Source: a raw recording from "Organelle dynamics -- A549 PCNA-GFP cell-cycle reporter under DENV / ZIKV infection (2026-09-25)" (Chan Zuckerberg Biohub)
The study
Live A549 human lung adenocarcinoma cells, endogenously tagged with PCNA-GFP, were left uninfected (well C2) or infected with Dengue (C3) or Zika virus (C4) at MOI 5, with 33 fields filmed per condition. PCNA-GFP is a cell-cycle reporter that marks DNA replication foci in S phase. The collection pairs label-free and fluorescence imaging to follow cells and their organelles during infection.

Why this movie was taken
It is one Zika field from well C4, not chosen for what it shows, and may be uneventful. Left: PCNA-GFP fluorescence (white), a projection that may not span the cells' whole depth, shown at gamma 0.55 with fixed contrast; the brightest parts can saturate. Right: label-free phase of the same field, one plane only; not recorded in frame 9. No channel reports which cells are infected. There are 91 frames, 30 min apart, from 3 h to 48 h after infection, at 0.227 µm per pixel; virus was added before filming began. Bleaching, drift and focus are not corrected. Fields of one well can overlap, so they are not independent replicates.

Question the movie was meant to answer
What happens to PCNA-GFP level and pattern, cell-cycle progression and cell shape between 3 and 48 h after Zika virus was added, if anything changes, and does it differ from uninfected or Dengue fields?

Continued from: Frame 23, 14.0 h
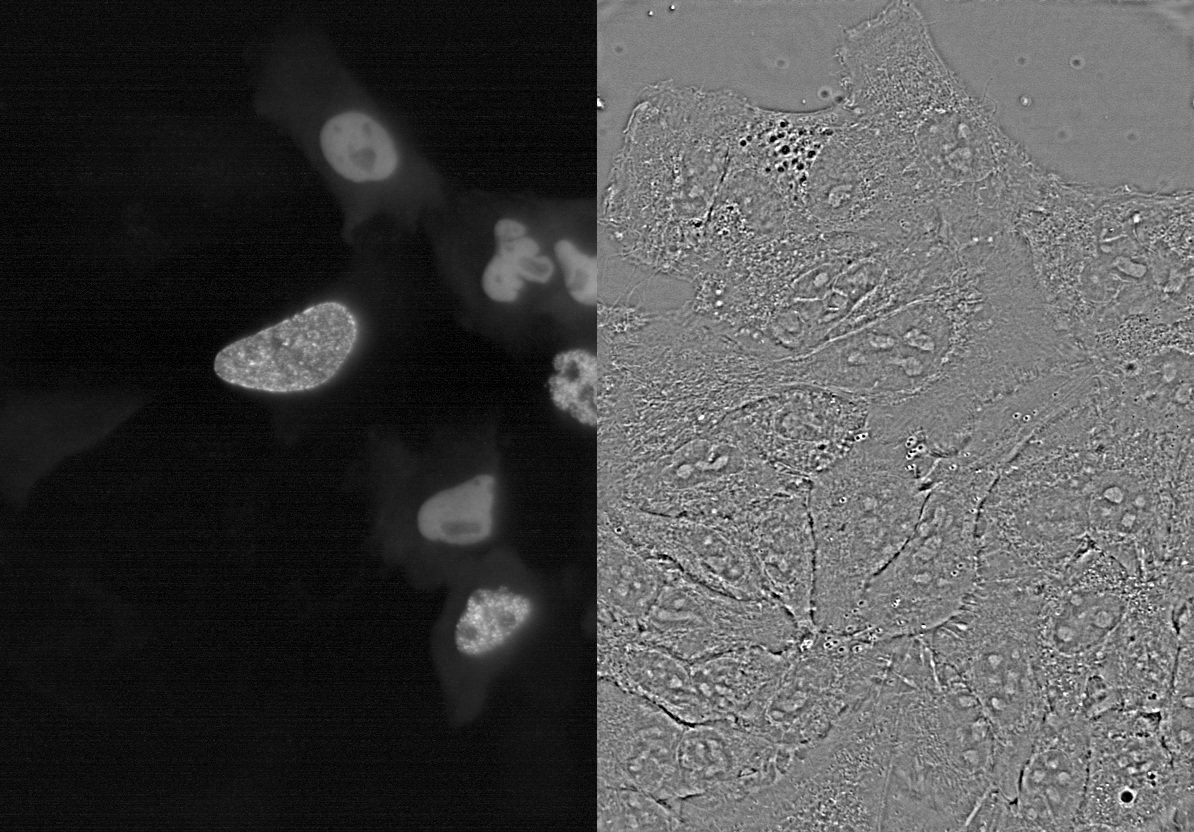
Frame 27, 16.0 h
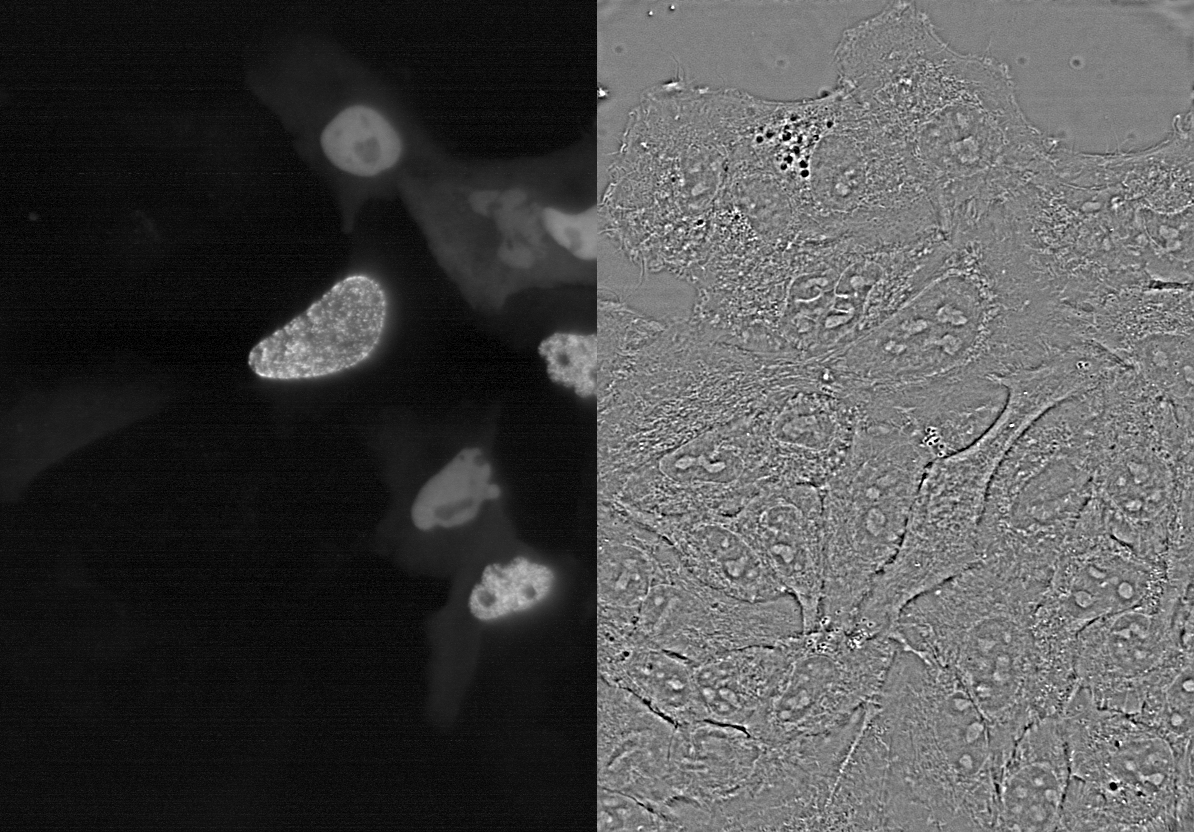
The lobed nucleus near the right field edge, until now smooth, probably ruptures its envelope without entering mitosis. Its PCNA-GFP drops sharply by 14.5 h as its own cytoplasm brightens, and by 15.0 h the two nearly match. The soluble clamp has therefore leaked out rather than been degraded. The cell stays flat and spread, which argues against mitotic breakdown. By 16.0 h the lobes faintly stand out again, suggesting resealing and slow re-import; in other cells ESCRT-III performs such repair (PMC5069351). Lobed, mechanically stressed nuclei are prone to rupture, so Zika need not be the cause, though impaired import or virus-induced envelope damage remains possible.

The smooth nucleus below grows a small bulge by 16.0 h, perhaps a herniation, but still retains PCNA.

The irregular nucleus keeps dense foci and a bright rim about 10.5 h after its first foci. Two S phases followed in uninfected fields of this experiment lasted about 13.5 and 15 h, so this does not indicate a slowed S phase. The two later S-phase nuclei also keep dense foci. No mitosis is clearly visible in this interval, too brief a gap to suggest a block.

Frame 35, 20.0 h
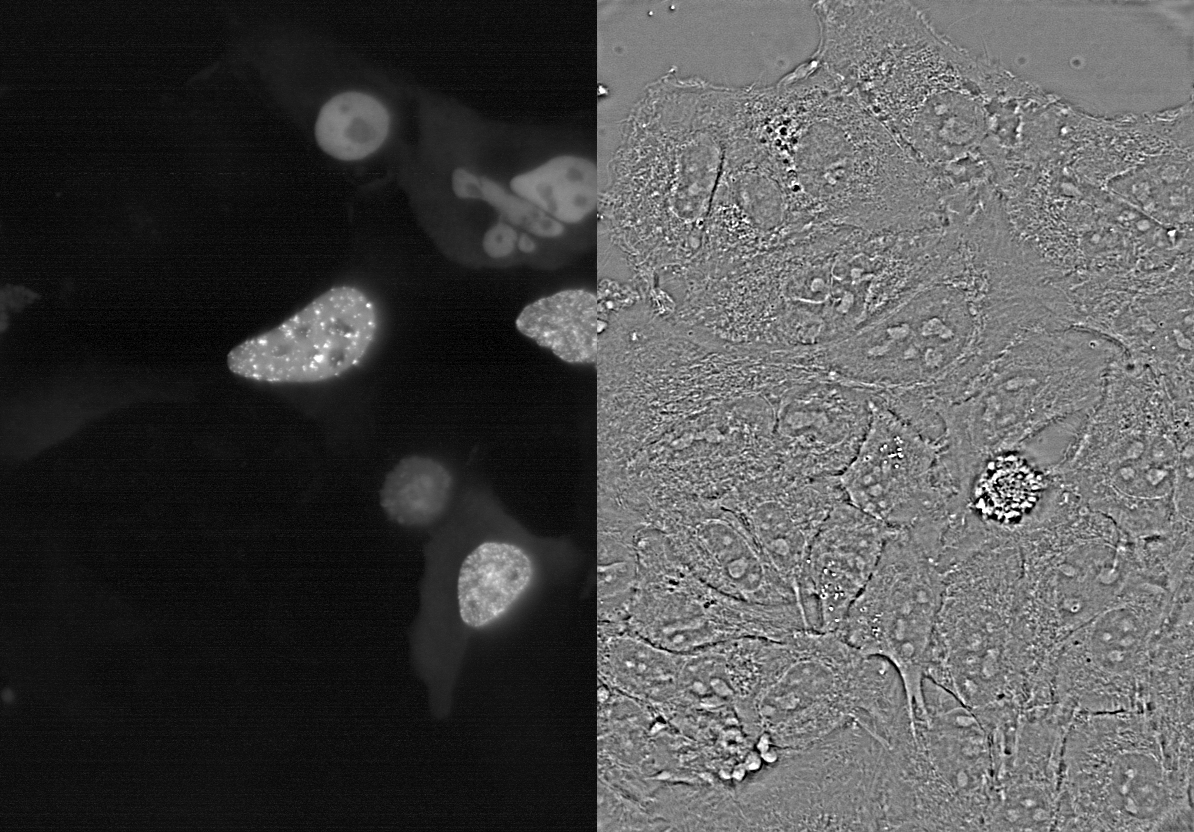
A labelled G1 cell probably loses nuclear integrity and then dies. By 16.5 h, PCNA-GFP has spread from its bulging nucleus into a cytoplasm that stays flat, so the envelope probably ruptured, supporting the herniation call. Recovery stays poor to 18.5 h; by 19.0 h the cell has contracted into a shrunken, blebbed body, still granular at 20.0 h. This resembles apoptosis more than mitosis, as it showed no visible S phase, but viral causation is unproven. The earlier ruptured lobed nucleus instead regains PCNA and nucleolar gaps, supporting resealing and re-import.

The irregular nucleus finally enters late S: fine foci coarsen by 17.5 h, become fewer and brighter by 19.5 h, then largely give way to diffuse PCNA at 20.0 h. Its S phase exceeds 14 h, mostly spent in the fine-focus stage. That is within the range of two uninfected S phases, about 13.5 and 15 h, so it is long but neither blocked nor evidently slowed by infection. The two later S-phase nuclei keep foci.

Division continues among unlabelled cells: one beside the leaking cell has split into two by 16.5 h, and another rounds at 18.5 h and is probably two respreading daughters by 19.5 h.

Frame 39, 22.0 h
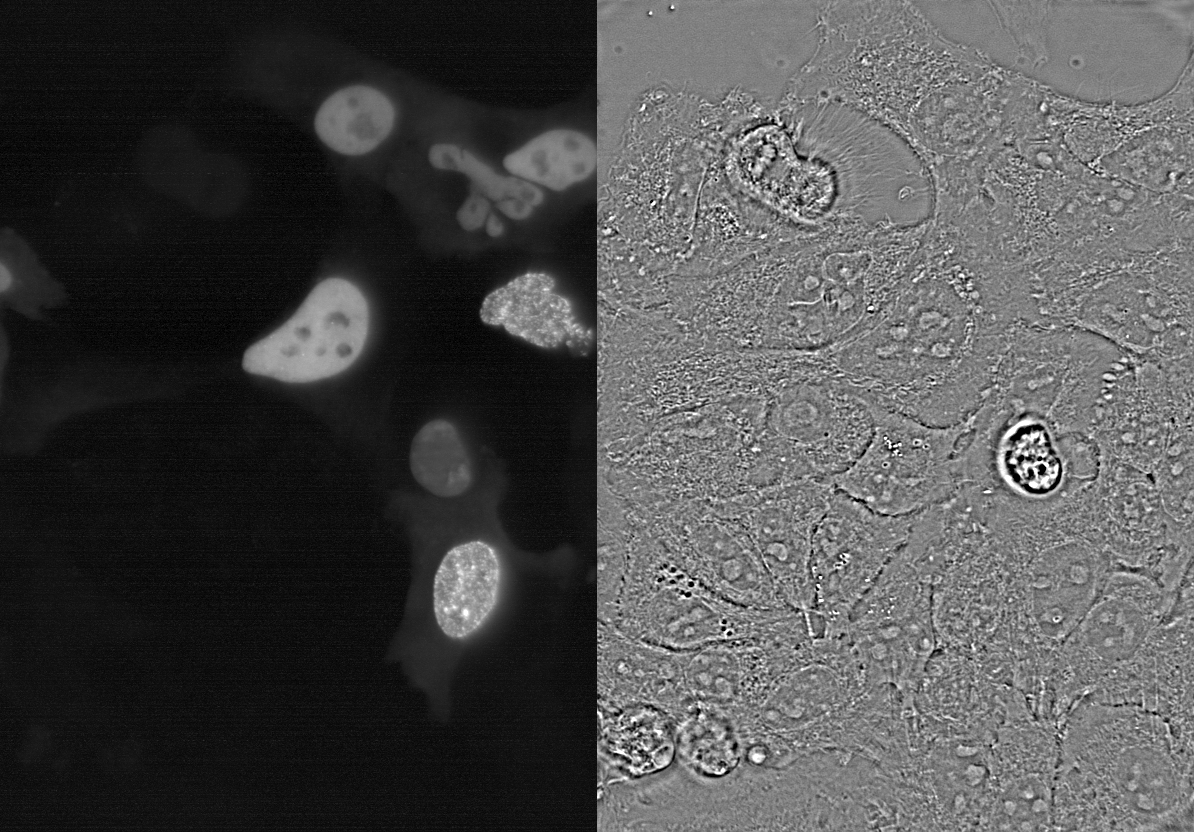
The irregular nucleus finishes its S phase and enters G2. Its coarse PCNA foci are reduced to a few tiny spots, mostly toward the nuclear edge, by 20.5 h and are nearly absent by 21.5 h, while the diffuse pool stays bright and the nucleoli intact. S phase has therefore completed about 15 h after the first foci, and prompt mitosis would argue against a G2 block. The lowest labelled nucleus forms brighter clusters, one beside a nucleolus, suggesting mid-S. The third S-phase nucleus keeps dense foci but becomes lobed and ragged, probably under mechanical stress.

The dying cell sheds its large blebs and becomes a compact body that retains diffuse PCNA-GFP, so its membrane has probably not ruptured. Right beside it an unlabelled cell draws in around a probable metaphase plate at 21.0 h and is flat by 21.5 h, so division continues next to death.

Two neighbours near the bottom of the field bleb and round up one after the other, more like death than division. A faintly labelled cell abruptly contracts into two lobes by 22.0 h, leaving retraction fibres; cytokinesis or collapse are both possible. Viral causation remains unproven.

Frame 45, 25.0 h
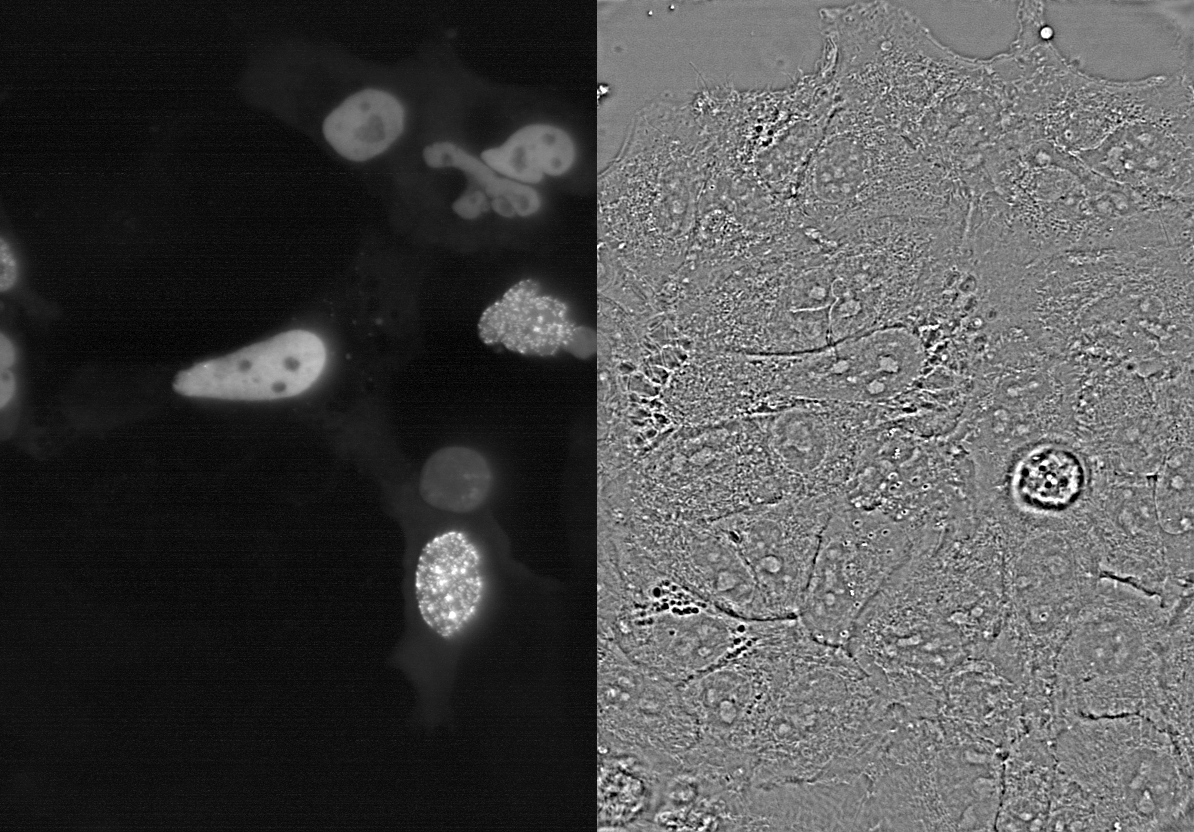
The irregular cell now looks delayed in G2 and stressed. About 3.5 h after its foci nearly vanished it has still not entered mitosis, whereas the two earlier cells were rounded or cleaving within about 1 to 2 h of their last foci. Its nucleus stays bright with intact nucleoli. A few tiny PCNA spots at the narrow end from about 23.5 h could be residual synthesis or repair. By 25.0 h the cell narrows and vesicle-like clusters flank its nucleus, some visible as PCNA-excluding holes, so its cytoplasm is probably vacuolating. In other cells, Zika causes ER-derived vacuolation (PMC6971992), but stress alone could do this.

The lowest nucleus builds brighter, coarser foci, consistent with mid-to-late S. The ragged nucleus keeps replicating and at 25.0 h has a smooth body beside it, perhaps a bleb.

The two-lobed cell was probably dividing: it is flat by 22.5 h, with a new boundary. The rounded pair near the bottom of the field never respread, supporting death.

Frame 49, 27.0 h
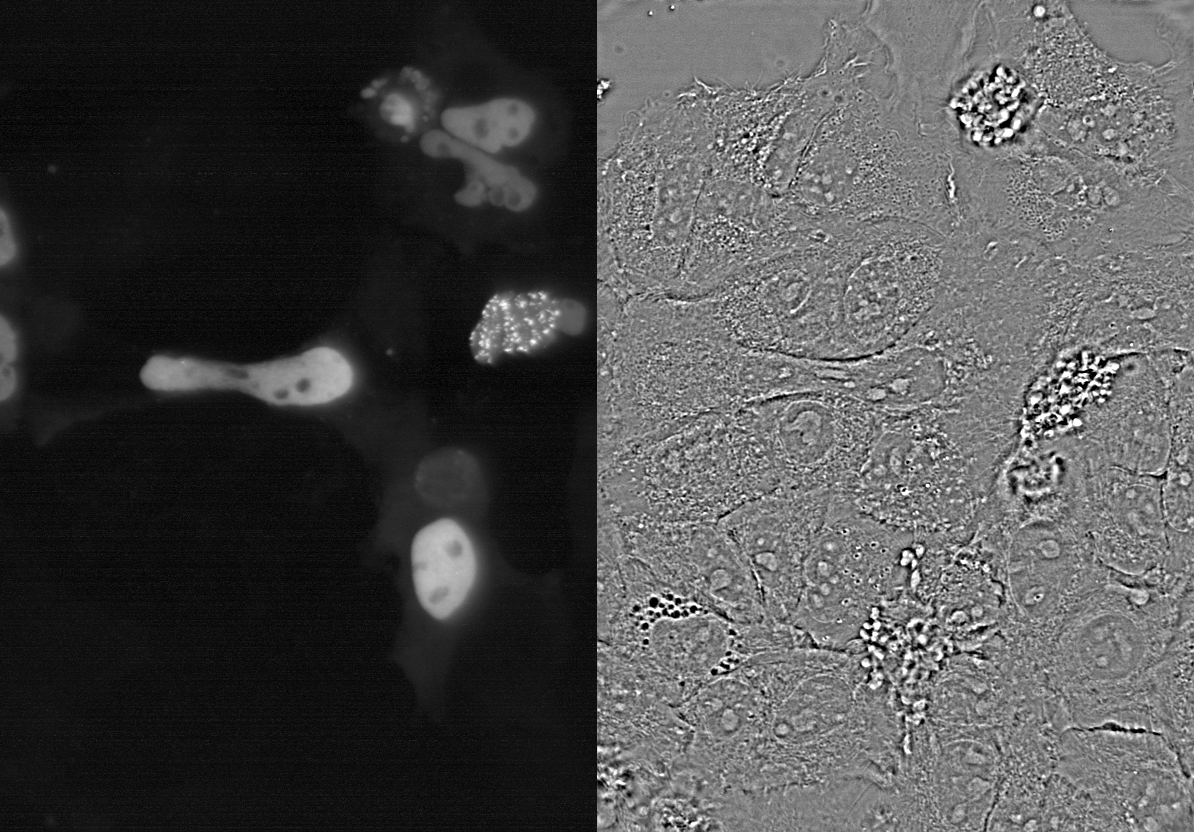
Apoptosis-like death now hits three cells within about an hour. The labelled cell near the free edge, smooth and nucleolated at 25.5 h, scatters into PCNA-positive fragments by 26.0 h and contracts into a blebbing cluster by 26.5 h. Caspase-driven dismantling would fit this speed and fragmentation; mitosis would not. An apparently unlabelled cell beside the older corpse erupts into blebs at 26.0 h, and another, farther down, at 27.0 h. Such clustering makes a Zika contribution more plausible, but only comparison with uninfected fields can test it.

Survivors still replicate. The lowest nucleus goes from many coarse foci to a few large ones at 26.5 h, then smooth at 27.0 h, entering G2 about 13 h after its first foci. The ragged nucleus gains coarser foci, suggesting later S.

The G2-delayed nucleus stretches into a dumbbell with intact nucleoli, so it is being deformed, probably by squeezing, not dividing. Its flanking vesicles have largely cleared, so the suspected vacuolation was transient.

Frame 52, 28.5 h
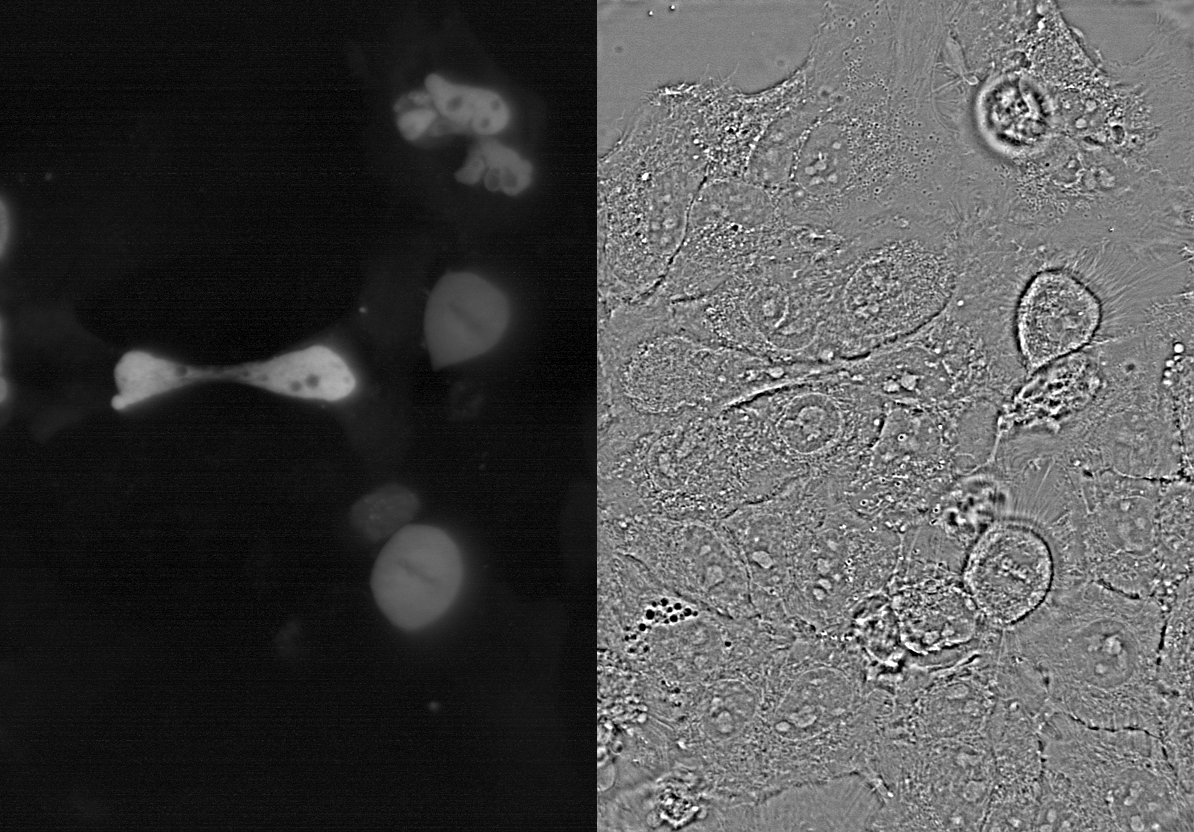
Two cells complete S phase and enter mitosis almost together. In the ragged nucleus, many coarse PCNA foci at 27.0 h give way to one or two specks by 27.5 h, so the clamp unloads rapidly as the last domains finish, about 15 h after its first foci. The lowest nucleus, already smooth, keeps its nucleoli until 28.0 h. By 28.5 h both cells are rounded, with PCNA-GFP filling the cytoplasm and excluded from a straight central bar. Condensed chromosomes lacking PCNA would explain this bar, so both are probably in metaphase, with G2 lasting only about 1 to 1.5 h.

The dumbbell nucleus is therefore an exception, about 7 h past its foci. Its waist thins to a narrow bridge, with a small bulge at one end, yet it keeps PCNA and nucleoli. Its envelope is apparently intact; squeezing or pulling fits better than division.

The cell dying near the free edge compacts from a blebbing cluster into a sphere. Zika imposes no uniform G2 block here.

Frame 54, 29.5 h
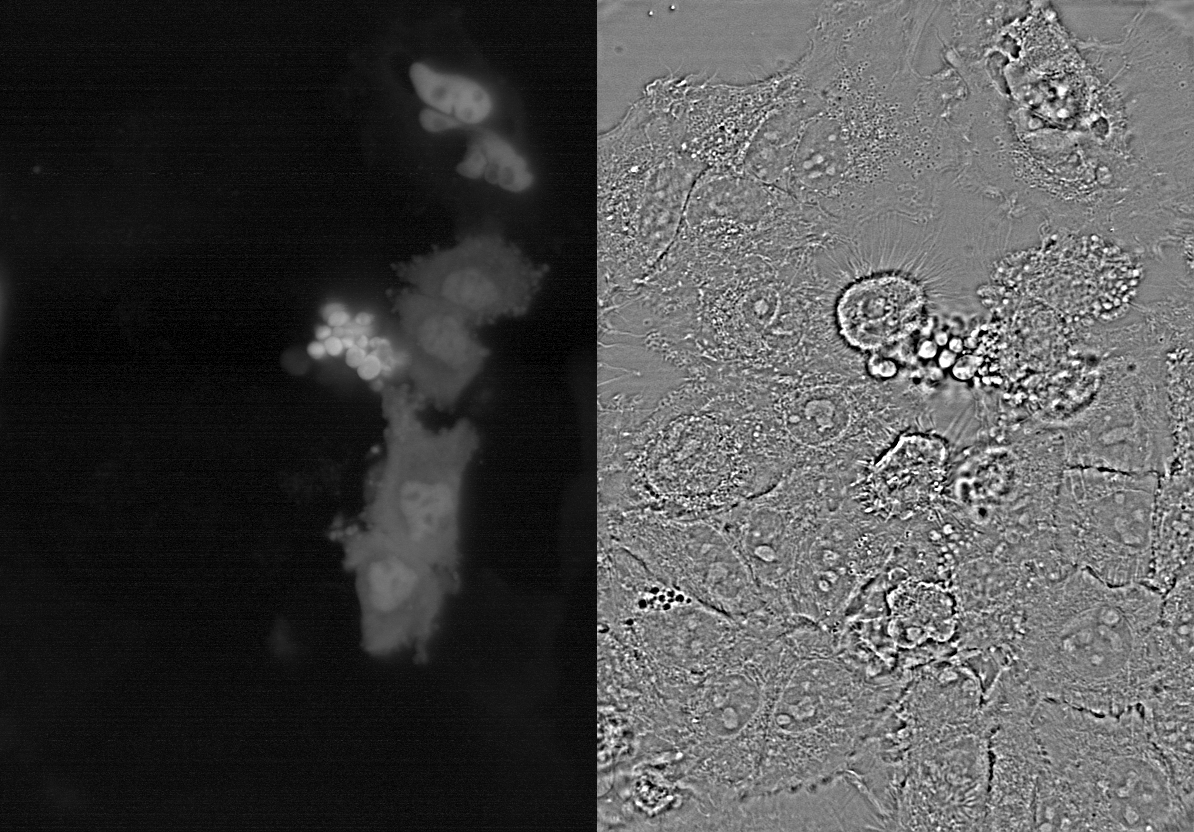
The dumbbell cell ends its roughly 8 h G2 delay by dying, not dividing. At 29.0 h its nucleus is still continuous and nucleolated, though its end bulge has grown. By 29.5 h it has become a tight cluster of bright, round bodies where one lobe lay, with a dimmer bleb alongside. Such rapid fragmentation suggests caspase-driven apoptosis; PCNA-GFP held inside the bodies argues against early lysis. Prolonged deformation, DNA damage or infection could each have contributed.

The two metaphase cells meanwhile divide normally, confirming that call. Both have cleaved by 29.0 h, with the lower daughters already spreading and blebbing while the upper pair is more compact. By 29.5 h all four have nuclei brighter than their cytoplasm, so envelopes have resealed and PCNA import has begun.

Beside the corpse, an apparently unlabelled cell rounds up on radiating retraction fibres, probably entering mitosis. Death and successful division thus coexist, which fits cell-by-cell fates rather than a field-wide block.

